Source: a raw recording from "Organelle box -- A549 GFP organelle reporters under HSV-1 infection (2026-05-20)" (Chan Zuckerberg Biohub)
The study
Live A549 human lung adenocarcinoma cells, each well carrying one GFP-tagged organelle marker, were infected with mCherry-tagged herpes simplex virus 1 (HSV-1) at MOI 3 or left uninfected, and imaged on a spinning-disk confocal.

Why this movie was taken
It is one field of infected well C2, from a collection filming several organelle markers with and without virus. With this marker there are 16 infected fields (C2) and 9 uninfected fields (D2); fields of one well may overlap and are not independent replicates. Four panels show the same field. Top left: GFP-MAP4, marking microtubules (maximum projection, which may not span the cells' whole depth). Top right: label-free phase, one plane. Bottom left: the virus's mCherry, which fills infected cells, one plane. Bottom right: Hoechst (DNA), one plane. There are 8 frames, at 0, 3, 6, 9, 12, 15, 18 and 21 h after virus was added; cells can move, divide or detach unseen between them. Scale 0.349 µm per pixel. Fluorescence is shown at fixed contrast with gamma 0.7, and the brightest parts can saturate. Bleaching, drift and focus are not corrected. The recording was not chosen for what it shows.

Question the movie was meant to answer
Do the microtubule marker, cell shape, viral mCherry signal and DNA stain change over 21 h after virus is added, and if so when and in which cells?

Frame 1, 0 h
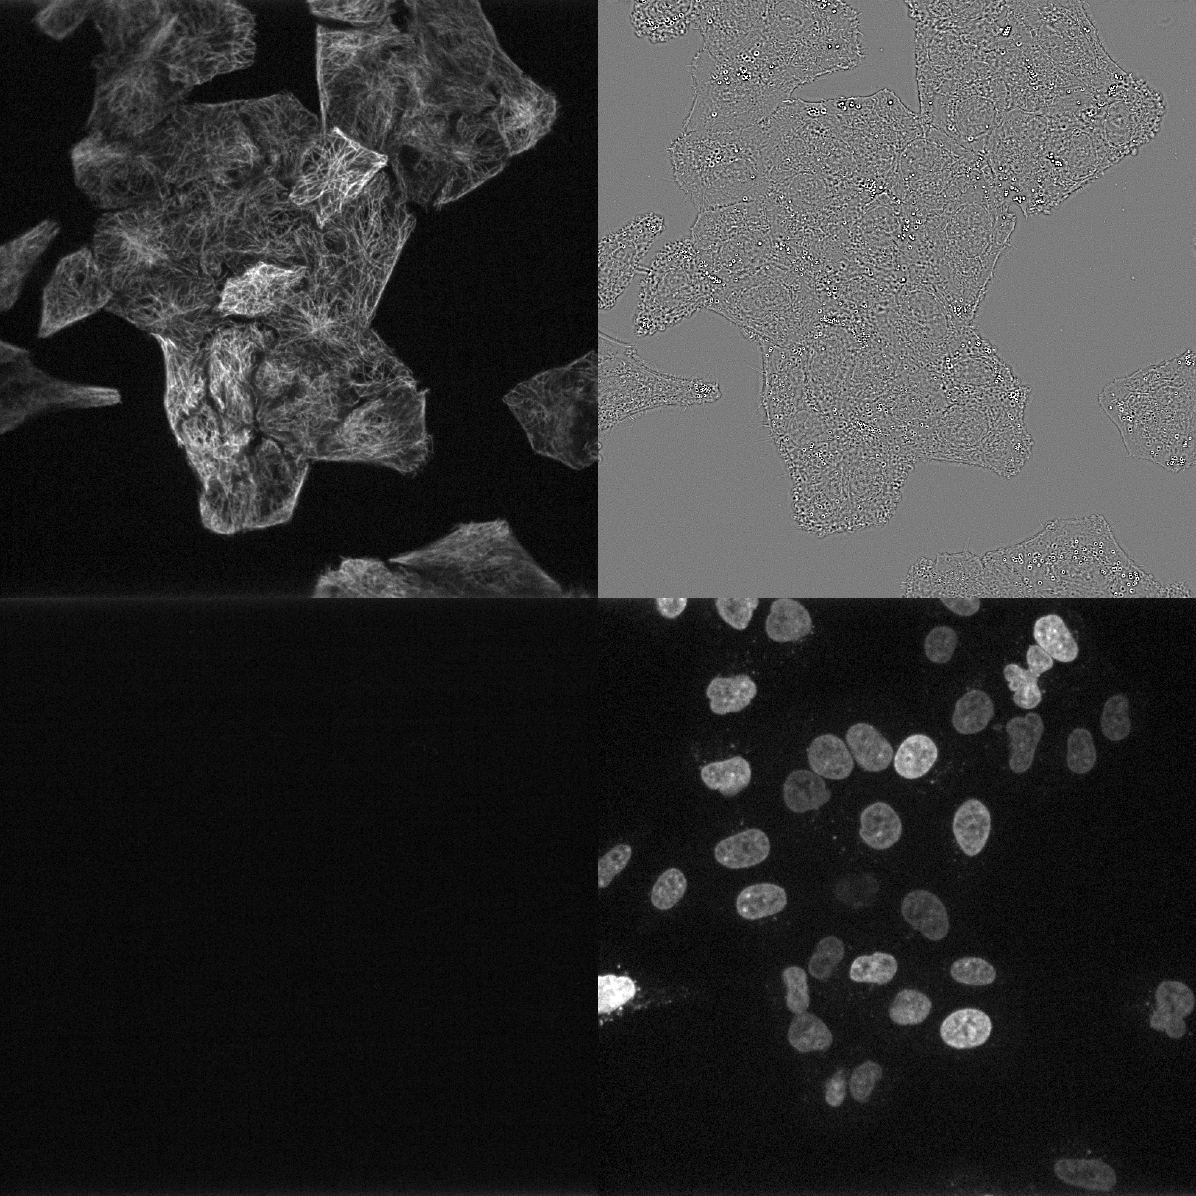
These A549 lung carcinoma cells are resting as spread, adherent epithelial islands, and virus has only just been added. GFP-MAP4 binds along the microtubule lattice, so it reports where polymer lies. Fine filaments fill most cells to their edges, in places fanning out from a focus that is probably the centrosome or the perinuclear region, and running parallel along free borders and in the tapered extension of a cell at the island's margin. A few cells are much brighter, which could reflect higher tagged-MAP4 expression or greater thickness as easily as denser microtubules.

In other work, incoming HSV-1 capsids ride dynein along microtubules to the nucleus, where viral DNA is transcribed and replicated; later, infection commonly rearranges microtubules, displaces host chromatin and rounds cells. The experiment asks whether and when that happens here, cell by cell.

No cell shows mCherry above background, as expected before viral genes are expressed; this cannot tell us which cells have taken up virus. Phase shows flat cells in close contact. Nuclei are mostly oval with textured interphase chromatin, some lobed, and no clear mitotic figures. Hoechst intensity already varies widely, with one saturated nucleus, so later differences must be judged against this baseline.

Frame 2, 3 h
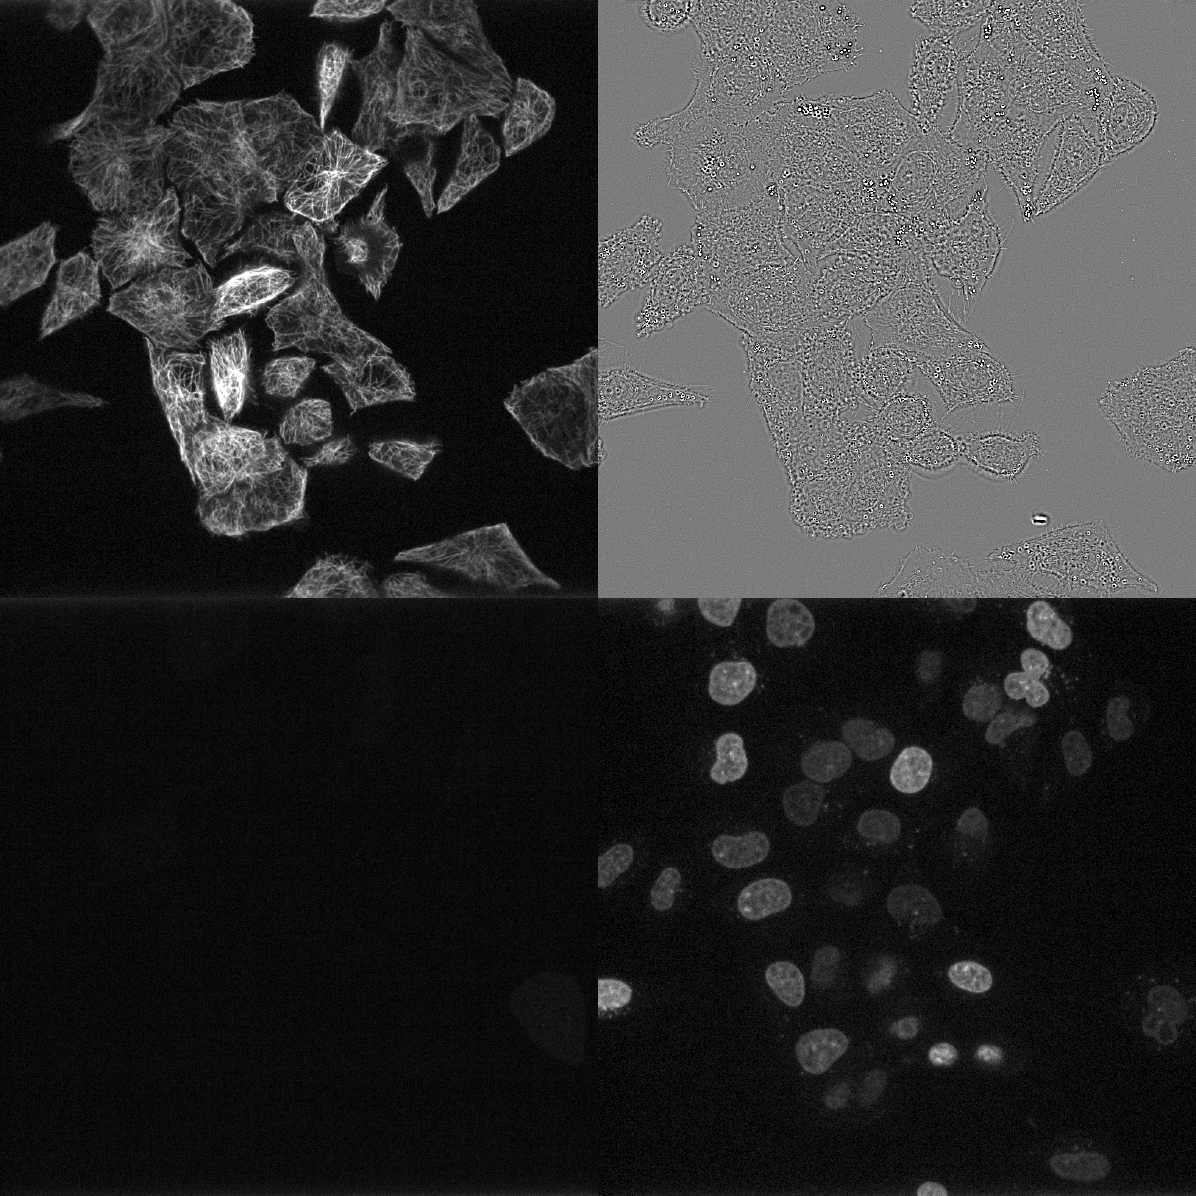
The island is loosening as its cells contract and pull apart. Cells toward the lower and right sides have shrunk into compact or spindle shapes, and some free edges have become concave with pointed tips, as expected when adhesions hold while the edge retracts. Microtubules persist as filaments but are redistributed: several cells show clearer radial or perinuclear arrays, and one at the island's right margin has a dense central ring. Phase still covers about 62% of the field while the MAP4 area falls from 54% to 47%, so many dark gaps are probably microtubule-poor margins rather than full separations.

A very faint mCherry signal fills the spread cell at the right edge, and a few others are barely above background, suggesting viral gene expression has begun. The right-edge cell has barely changed shape, so contraction does not track mCherry. Uninfected fields on the same schedule spread instead, which favours early infection over shared handling.

At the lower margin one large nucleus is replaced by two small, bright ones, in paired compact cells joined by a narrow neck: a late cytokinesis. Median Hoechst falls by about 40%, more than in most uninfected fields, so bleaching alone is unlikely.

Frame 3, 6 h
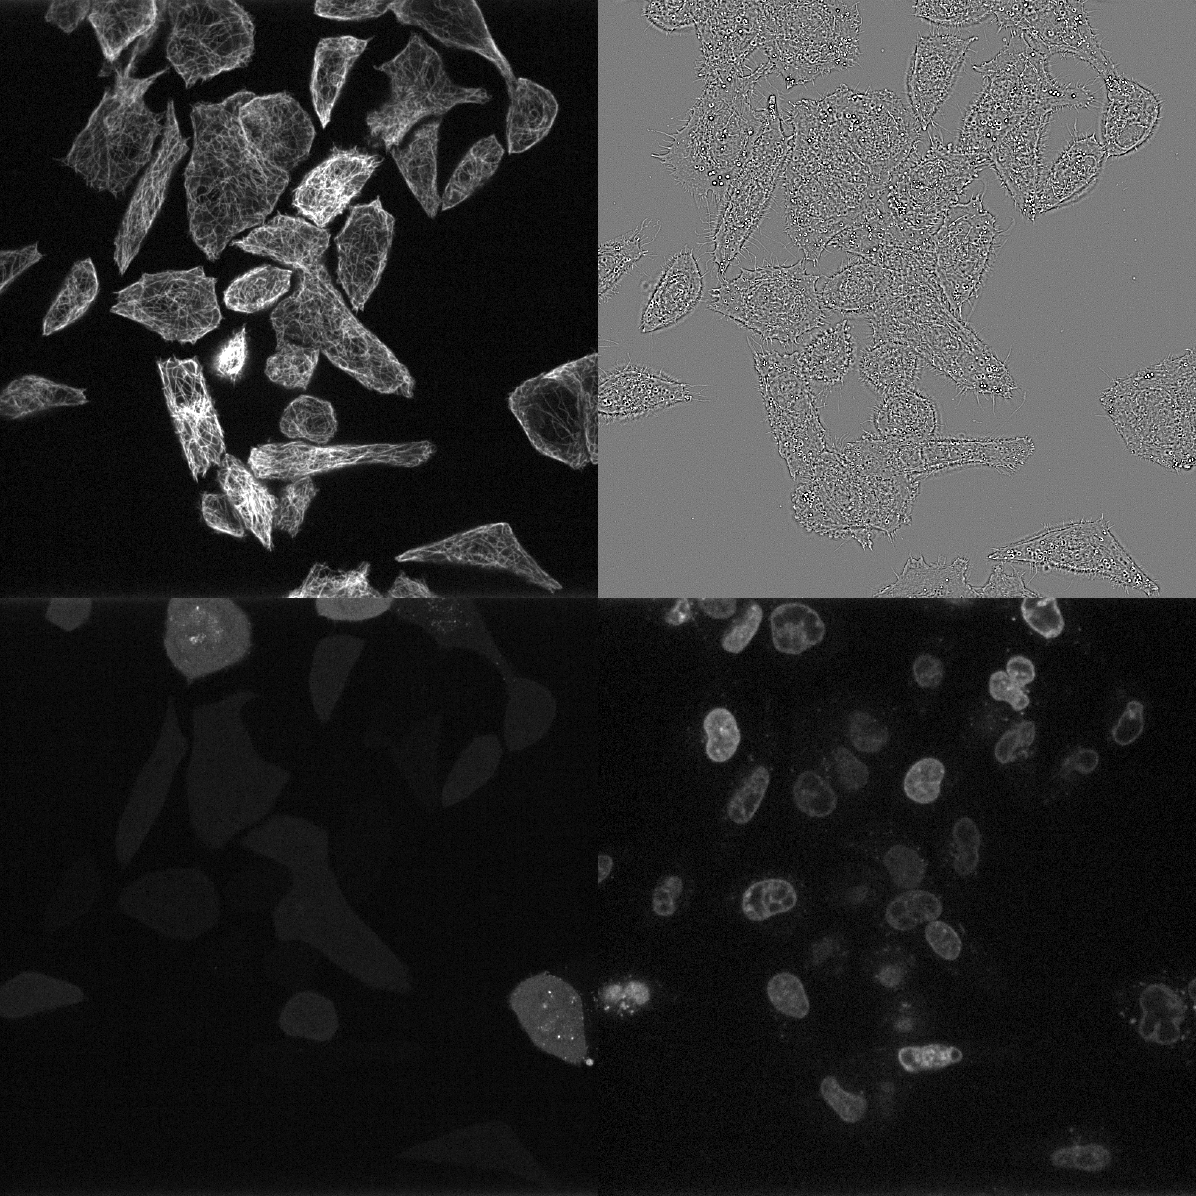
Viral gene expression has spread through much of the island but out of step between cells: mCherry is strongest in the right-edge cell that showed it first and in two cells at the top, faint in many others, barely detectable in the long lower cell and undetectable in several MAP4-bright cells. Onset in other HSV-1 work can differ by more than 3 h between cells (PMC5671993). Bright puncta already accompany the diffuse signal in the right-edge cell and two upper cells; they could be compartments holding tagged viral product, or lysosomes.

Host chromatin is being reorganised. The right-edge nucleus and several others now have a Hoechst-bright rim around dark interior areas, consistent with viral replication compartments pushing chromatin outward, though nothing here marks viral DNA.

Microtubules persist but lose their radial foci, becoming curved meshworks and edge bundles; the dense central ring seen at 3 h is gone. HSV-1 disrupts centrosomal nucleation in other systems, which could explain this. Cells keep narrowing and separating, including some without mCherry, leaving probable retraction fibres.

The dividing pair is replaced by one elongated cell whose bright-rimmed, compound nucleus holds roughly the Hoechst signal of both daughters, so cytokinesis probably regressed, or the daughters fused.

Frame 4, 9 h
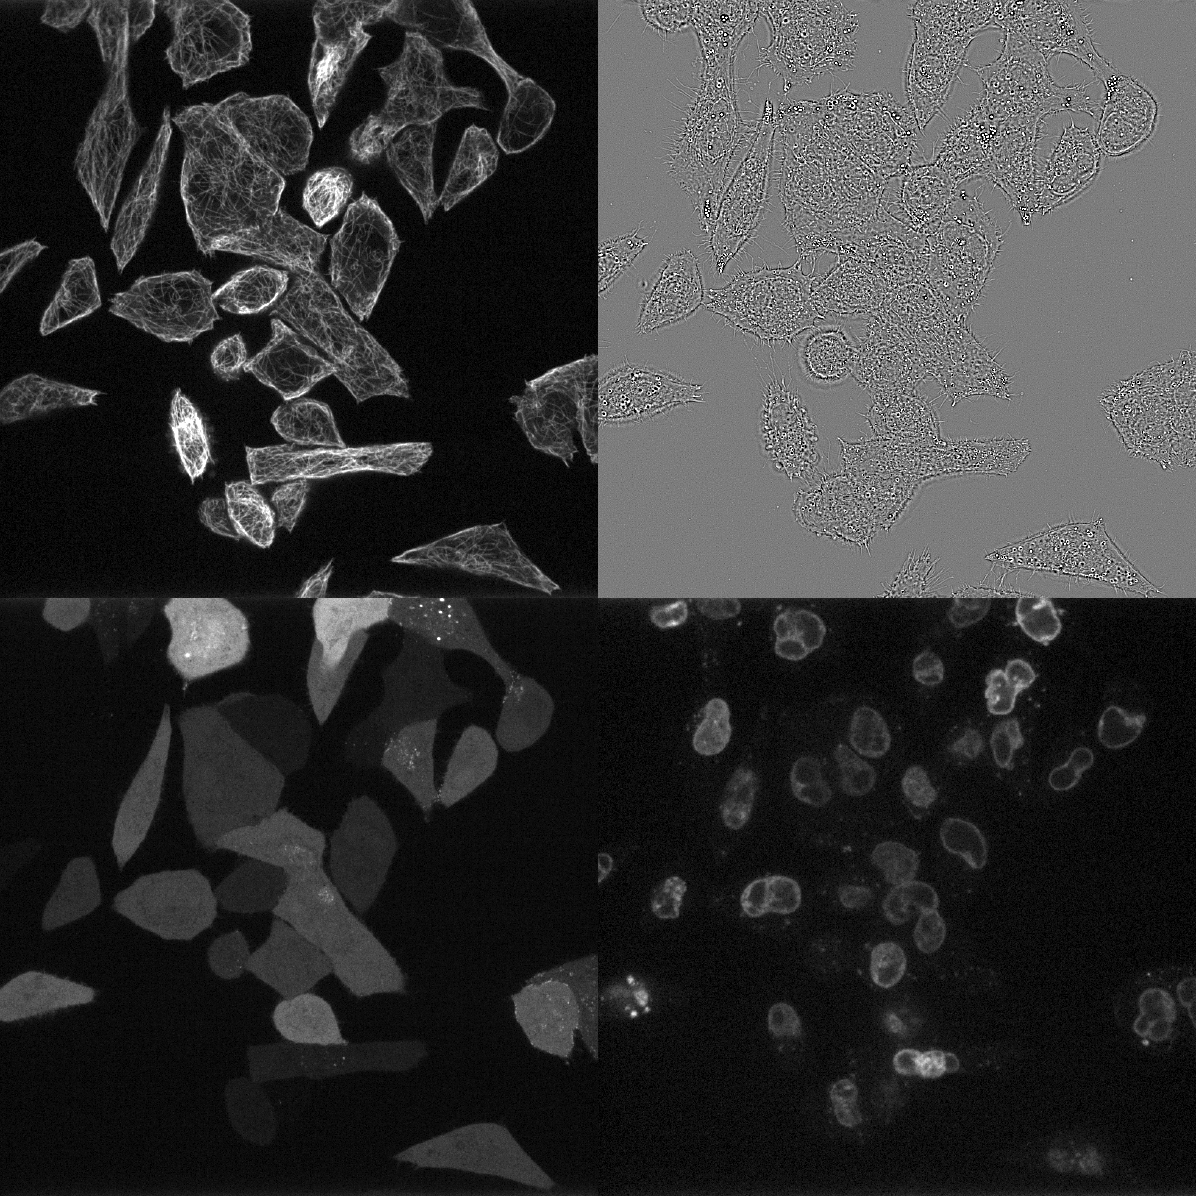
Viral gene expression is now accelerating across the island: mCherry rises clearly in most cells that were faint at 6 h, with the upper cells brightest, and has appeared in several that lacked it. Puncta, first seen at 6 h, are now in more cells, some clustered beside nuclei.

Chromatin marginalisation is spreading too, with more nuclei hollow, bright-rimmed or lobed, probably as replication compartments enlarge. The long lower cell already had a rimmed nucleus at 6 h, when its mCherry was barely detectable, and now shows clear faint signal, so the reporter may lag nuclear change.

Microtubules remain polymerised as curved meshworks and edge bundles, even in strongly mCherry-positive cells. The right-edge cell's border has become ragged, and a second, dimmer mCherry-positive cell now shows behind it. Two MAP4-bright cells without evident mCherry compact sharply, while another cell spreads, so shape still does not track mCherry. One small, formerly MAP4-bright cell rounds up with a phase halo just as it gains diffuse mCherry and a few puncta; it shows no condensed chromosomes, so this looks like an infected cell rounding rather than mitosis.

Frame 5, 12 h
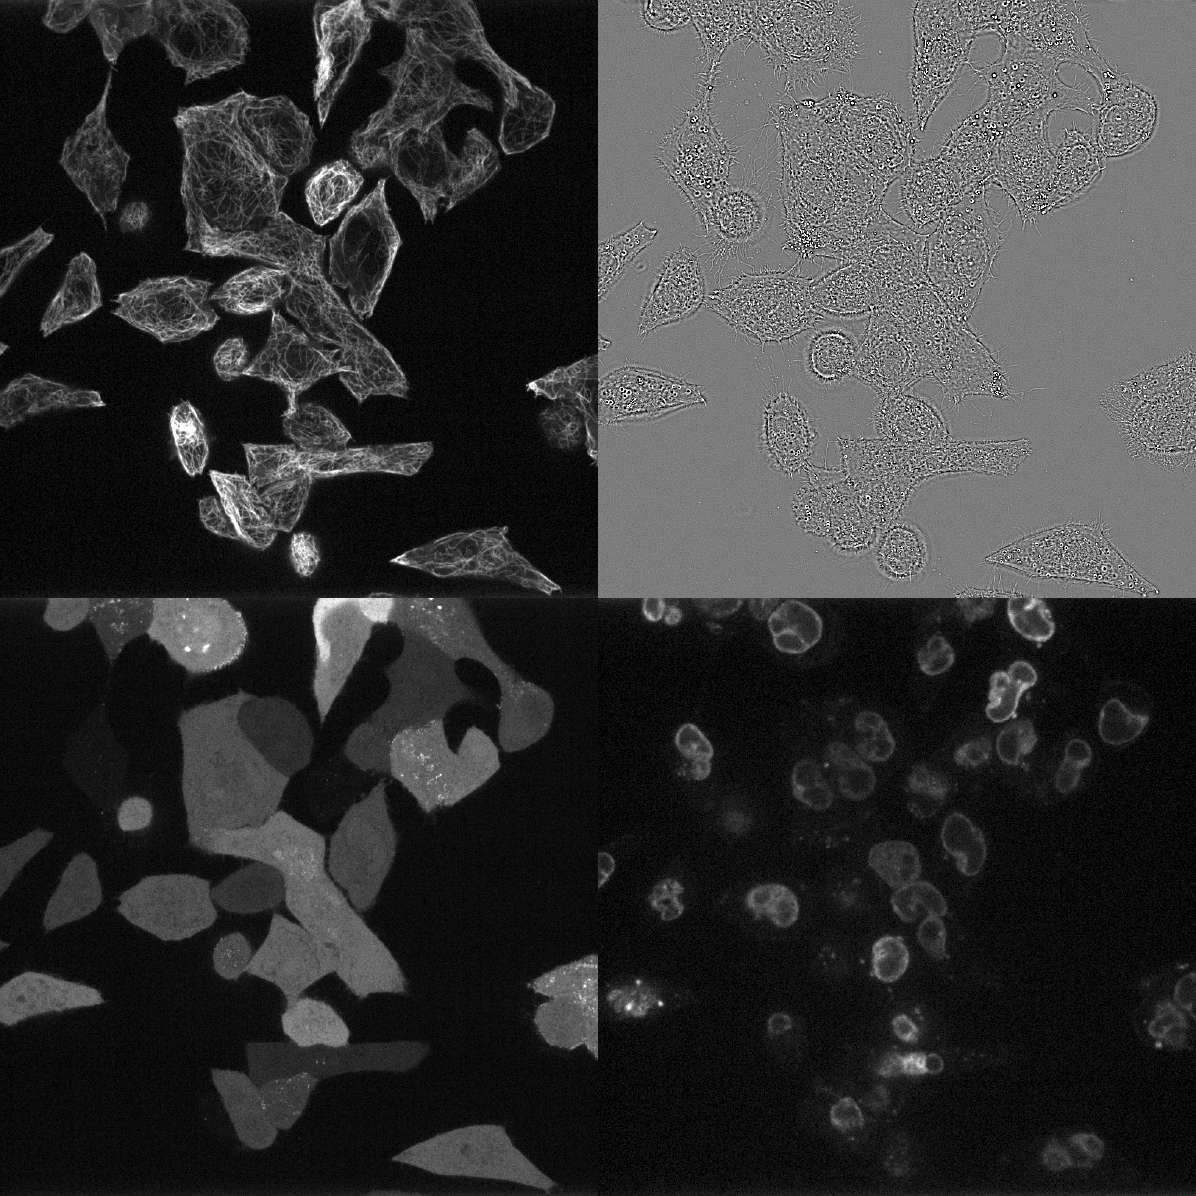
Infection is moving into a phase of cell-shape failure, though unevenly. The mCherry-positive spindle cell on the left of the island has collapsed into a small ball with radiating retraction fibres, so adhesion and cytoskeletal tension have changed within 3 h. Yet a MAP4-bright cell near the lower edge also rounds without evident mCherry. The small cell that rounded by 9 h is still round, with brighter mCherry and more puncta, making ordinary mitosis still less likely.

Two neighbouring mCherry-positive cells at the upper right now form one U-shaped body, with continuous mCherry and microtubules and two nuclei. HSV-1 glycoproteins can fuse cells, so this is possibly a syncytium, but close contact or overlap could look similar.

mCherry keeps rising in many cells, and puncta multiply, some lining the border of the bright upper cell; these may be viral assemblies or membrane compartments. Hollow, rimmed nuclei persist. Most cells retain filaments. The right-edge cell has drawn its mCherry and microtubules into a rounded body, while a brighter neighbour's pointed lobe now lies over its former tip; the wide phase margin is thus mostly retraction fibres and that neighbour, not spread cytoplasm that has lost microtubules.

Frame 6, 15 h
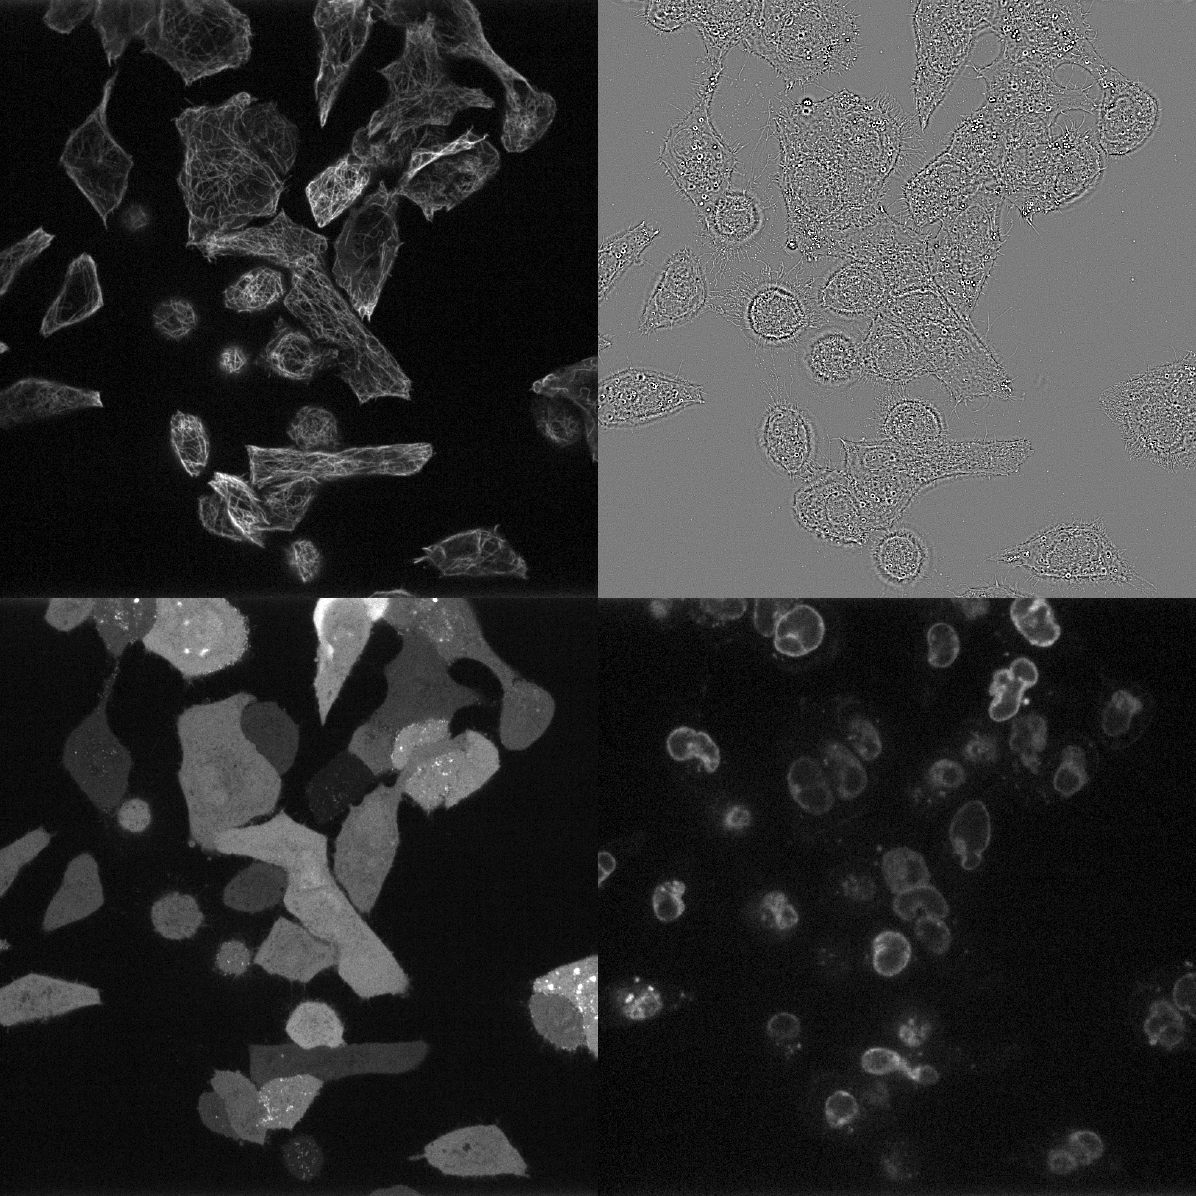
Rounding is becoming the common late outcome, and in at least one cell microtubules leave the margin before the body follows. The triangular cell mid-island has pulled its microtubules into a ring around the nucleus while its mCherry still fills an angular footprint, probably as peripheral microtubules depolymerise or are drawn inward. Its oval neighbour on the left has collapsed into a ball with retraction fibres, the cell above the long lower cell has rounded, and the lower-right cell has withdrawn its tips. Even rounded cells keep filaments, so shape failure does not require complete microtubule loss, although MAP4 is dimmer across the field.

The lower-edge cell I described as rounded without mCherry now has faint signal and puncta, so it may already have been infected. A bright-MAP4 compact cell, marginal at 12 h, becomes clearly though weakly positive while spreading out; another, lower left, remains negative.

The U-shaped body has closed up. A dimmer strip crosses its mCherry exactly where a thick new MAP4 bundle lies; it overlies part of one nucleus, with puncta on both sides, so it need not be a boundary between two cells. Fusion versus overlap stays open. Rimmed, lobed nuclei persist.

